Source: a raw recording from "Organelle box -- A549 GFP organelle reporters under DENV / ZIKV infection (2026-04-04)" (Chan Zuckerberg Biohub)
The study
Live human lung adenocarcinoma A549 cells, each well carrying one GFP-tagged organelle marker, were imaged in 3D every 6 h on a spinning-disk confocal, uninfected or with Dengue or Zika virus, one well per condition for this marker.

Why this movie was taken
It is one of 9 fields from the Zika well (C3) of the NCLN line, in a collection made to follow organelles over time under the three conditions; nobody picked it for what it shows. Left panel: GFP-NCLN, an endoplasmic reticulum marker, as a maximum projection that may not span the cells' whole depth, reduced in size, gamma 0.7, fixed contrast, brightest parts may saturate. Right panel: label-free phase of the same field, one plane, reconstructed from brightfield. 0.352 µm per pixel. Only 5 frames, at 0, 6, 12, 18 and 24 h after the first; filming began a few hours after virus was added, exact delay and dose not given. No channel reports which cells are infected. Cells can move, divide or detach unseen between frames. Bleaching, drift and focus are uncorrected. Fields of one well may overlap and are not independent replicates.

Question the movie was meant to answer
Do the ER reporter's distribution and brightness, and the cells' shape and number, change over 24 h in the Zika-exposed well, and how does this compare with the uninfected and Dengue wells?

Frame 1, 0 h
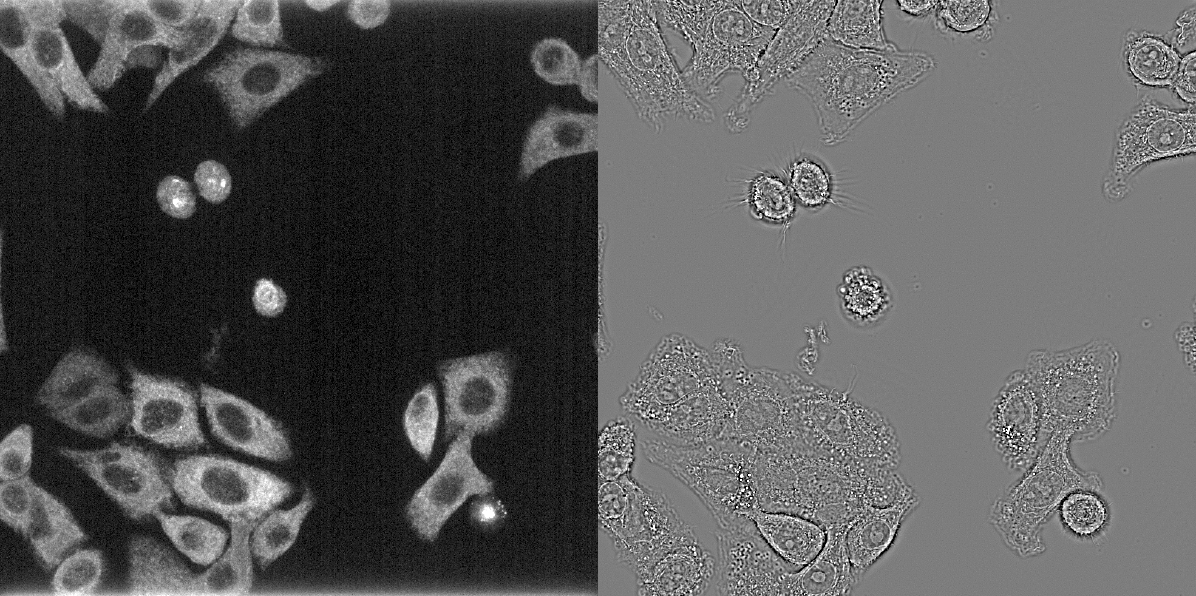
These A549 lung epithelial cells carry GFP on nicalin (NCLN), a membrane protein of the endoplasmic reticulum (ER). In other work, nicalin partners with TMEM147 and NOMO at the translocon that helps insert multi-spanning membrane proteins [PMC7505659]. The ER matters here because Zika translates its polyprotein across this membrane, then bends the membrane into replication vesicles and often gathers ER beside the nucleus. The experiment asks whether the reporter's layout and level, and the cells' shape and survival, shift over the next day.

At this point, a few hours after virus addition, most cells look healthy: they lie flat in islands, with thin edges facing open substrate. Their NCLN signal fills the cytoplasm around a dark nucleus as a fine, fairly even haze, with no consistent one-sided perinuclear mass. Expression differs between neighbours, so brightness alone cannot identify infection.

A few cells are round. Two touching cells of similar size are tethered by radiating retraction fibres, which suggests recent division, though loss of adhesion is possible. A solitary cell is fringed with small blebs, and another round cell beside the small cluster holds NCLN in an intense clump; both may be stressed or dying, although living cells that have lost adhesion also bleb. Rounding also thickens cells, raising projected brightness. Whether virus contributes cannot be told yet.

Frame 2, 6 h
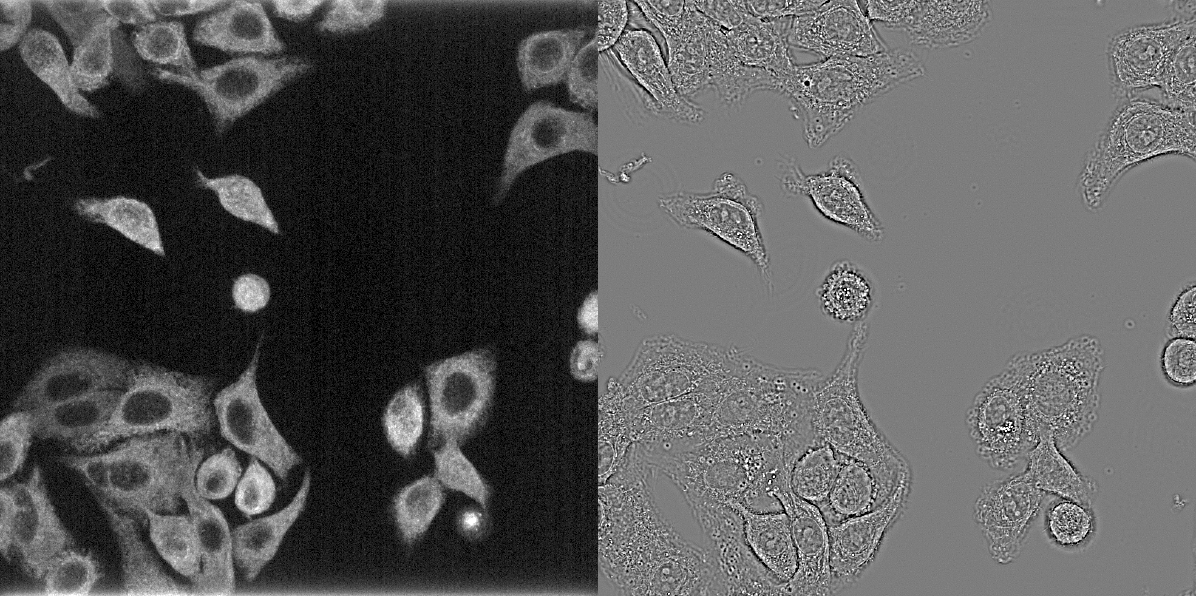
The population is still dividing and respreading, with little sign of virus-driven damage. The two tethered round cells have flattened into separate, similar-sized cells with ruffled edges, which strengthens the reading that they were daughters finishing division rather than cells losing adhesion. In the large island, two small, compact cells now lie side by side where one broad cell had been, and the small cluster's lower cell appears to have been replaced by two. Both are probably divisions, though mitosis itself fell between frames.

Spread cells keep NCLN as a fine haze around a dark nucleus, so any early replication sites have not visibly reorganised the ER at this resolution. An island-edge cell has extended a thin process toward the solitary round cell, probably during migration.

That solitary cell has not respread and now shows NCLN throughout, without a clear nuclear gap. With the clump-bearing cell also still round, lasting stress or death looks likelier than brief mitotic rounding, but infection cannot be assigned as the cause.

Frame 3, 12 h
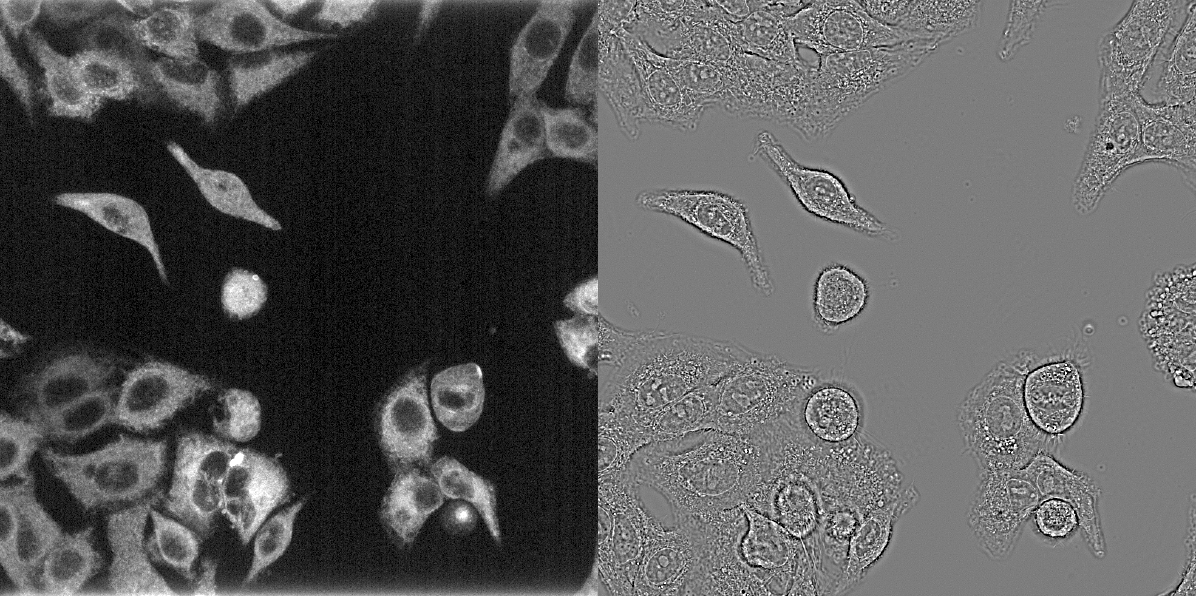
The first strong candidates for ER remodelling appear while division continues. Where the two compact cells lay in the large island, two larger, brighter cells now meet at a seam lined with intense NCLN deposits, and each holds several rounded NCLN-poor compartments. These could be lobed or multiple nuclei, vacuoles or engulfed bodies. In other work Zika can trigger ER-derived vacuoles, but infection is unproven here. One cell in the small cluster also gathers NCLN beside its nucleus, as replication sites might; polarity or thickness could do the same.

The cluster's broad cell has probably rounded into mitosis: retraction fibres anchor it, and NCLN surrounds a narrow central bar, as when ER is excluded from a metaphase plate. At the island edge, the cell with the thin process is replaced by a round, unevenly labelled one, of uncertain fate.

The two mid-field daughters have elongated into bipolar shapes, probably migratory. The solitary round cell still has not respread, though its outline is smoother, so death is not established.

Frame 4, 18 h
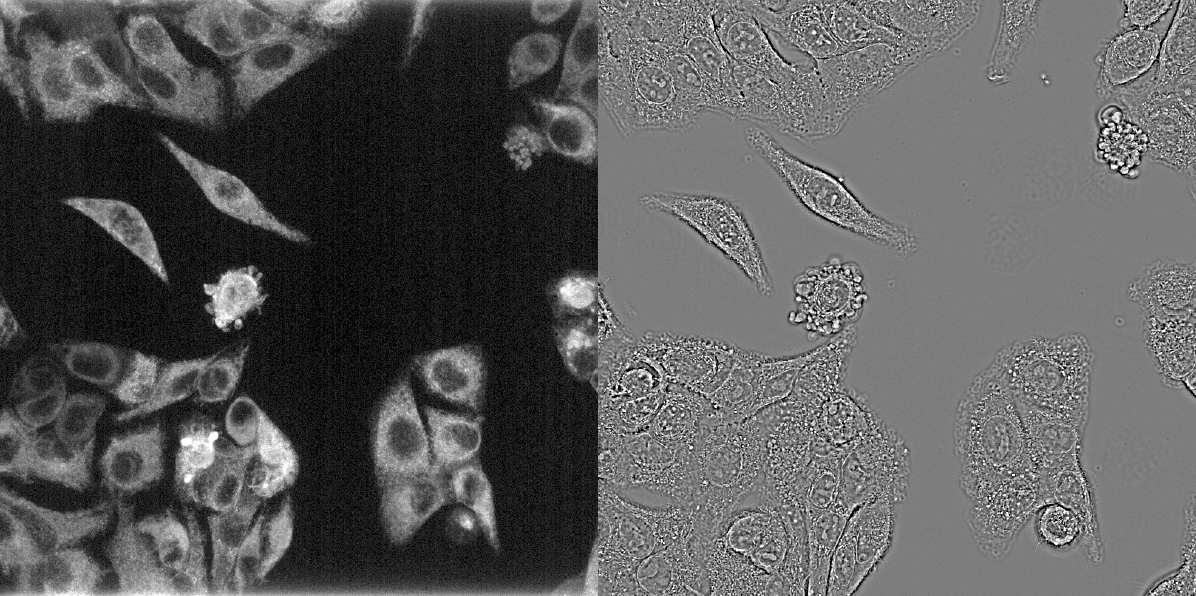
Death now runs alongside division, in scattered cells, while ER condensation becomes clearer in a few others. At the tip of the upper-right island, where a spread cell lay, there is a grape-like cluster of blebs with weak NCLN, probably an apoptotic cell whose contracting cortex has fragmented its body. The solitary round cell blebs again, now with larger blebs that contain NCLN membrane. It was fringed with blebs at the start and smooth six hours ago, so its cortex still appears able to change; blebbing alone does not prove death.

The small cluster's rounded cell appears to have finished mitosis: two flat cells with clear nuclei occupy its place. The perinuclear NCLN gathering nearby has become more even, weakening it as a replication-site candidate.

Stronger candidates lie elsewhere. Two touching cells at the field's right edge, round when they entered view at 6 h, now hold compact NCLN masses about three times the typical cell signal, with dim cytoplasm around them. In the large island, the two bright cells no longer share their seam: one has contracted around intense deposits, while the other keeps a mottled, NCLN-poor region. In other work Zika gathers ER into dense perinuclear replication compartments [PMC10754076]; membrane damage or engulfed debris remain possible. Most spread cells keep their even ER haze.

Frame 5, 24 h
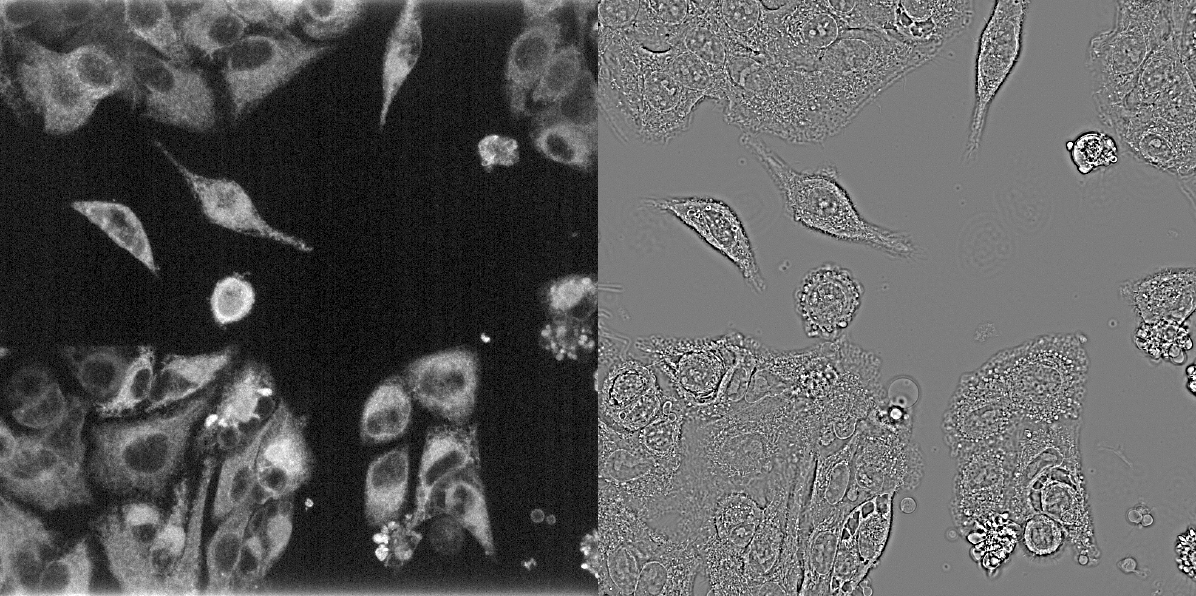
Death becomes more frequent over this interval, while division probably continues. In the small cluster, a grape-like mass of blebs with intense NCLN fragments sits where a spread cell lay. One of the right-edge pair, which held a compact NCLN mass before, has broken up similarly, and so has a cell at the lower right edge; all three fit apoptosis. The earlier blebbed body has shrunk and separated from its island, as a dead cell losing adhesion would. The cluster's broad cell appears replaced by two compact cells with facing nuclei and NCLN at opposite ends, probably new daughters.

The solitary cell has drawn its ER back from the blebs into an even rim around a dimmer centre, although smaller blebs still fringe it, so its blebbing is only partly reversed. The round cell beside the cluster has lost its bright NCLN clump, through breakdown or movement out of the imaged depth.

In the large island, the deposit-bearing cell appears to persist, and several cells hold dense NCLN, tens to about 200 µm² across, on one side of the nucleus. Large phase-dark spaces have opened around rounded cell bodies there and in the cluster, either vacuoles or gaps. In other work Zika gathers ER into perinuclear compartments of 50–300 µm² [PMC10754076] and can induce ER-derived vacuoles [PMC6971992]. Crowding and thickness can also concentrate signal, most cells keep an even ER, and nothing here marks which cells are infected.

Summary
The endoplasmic reticulum (ER) of these A549 cells holds nicalin (NCLN), which in other work helps insert membrane proteins. Zika uses the same organelle to make its polyprotein and build replication vesicles. At 0 h, most cells were spread, with NCLN in a fairly even haze around the nucleus. By 6 h, two round cells had respread as probable daughters, which became bipolar by 12 h. A cell that rounded by 12 h had probably divided by 18 h, and the large island grew more crowded. From 12 h, a few island cells held intense NCLN deposits and rounded NCLN-poor compartments; by 18–24 h, several cells held compact NCLN masses beside the nucleus, and phase-dark spaces had opened around some cell bodies. A solitary cell stayed round throughout, blebbed at 0 h, was smooth at 12 h, blebbed strongly at 18 h and kept smaller blebs at 24 h. One fragmented cell, probably apoptotic, appeared at 18 h, with three more by 24 h. Division and scattered death therefore ran together, while most cells kept an ordinary ER layout.

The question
Yes for a minority of cells. Overall NCLN brightness hardly changed, but dense one-sided NCLN, deposits and mottling spread through part of the population (12–24 h). Shape changed through respreading, elongation, blebbing and fragmentation. Cell-covered area rose from about 37% to 51%, so cell number probably rose despite deaths, though movement across the field edge prevents a firm count. Other fields give context: in three Zika fields including this one, unusually dense NCLN occupied about 4–5% of cell area at 0 h and 6–7% at 24 h. In two uninfected fields it fell from about 3–4% to below 2%, and fragmented bodies stayed rare. One Dengue field gained both dense NCLN (0.3% to 4%) and fragmentation. Rounded cells inflate this measure, especially here at 0 h, and there is one well per condition. The pattern therefore fits flavivirus infection but cannot assign any one cell's remodelling or death to Zika without an infection marker.

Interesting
1. Living cells may be taking up neighbours. The round cell beside the small cluster kept a bright NCLN clump to 12 h, dimmed by 18 h and had lost it by 24 h, when its body was still visible in phase and nestled among neighbours. Rounded bodies also appear within the large island at 12–24 h. This could be clearance of dead cells or entosis, but overlap or a shift out of the imaged depth is possible; confidence is low to moderate. Full z-stacks with membrane and LAMP1 labels would test it.

2. The solitary cell's blebbing came and went (0, 12, 18 and 24 h), and NCLN membrane that had entered the blebs was largely drawn back by 24 h. It may have kept contractility and membrane integrity despite failing to spread. The shape change is clear, the cause uncertain. Imaging every few minutes with a caspase reporter and a dead-cell dye, with and without ROCK inhibition, would test it.

3. Compact NCLN masses may be viral replication compartments, and one cell that held such a mass at 18 h had fragmented by 24 h. In other work Zika concentrates ER into perinuclear compartments of 50–300 µm², a range that several masses here fall within [PMC10754076]. The brightest deposits could instead be reporter aggregates or engulfed debris; confidence is moderate for ER condensation and low for its cause. NS3 or dsRNA staining, a second ER marker and correlative electron microscopy, with uninfected controls, would distinguish them.

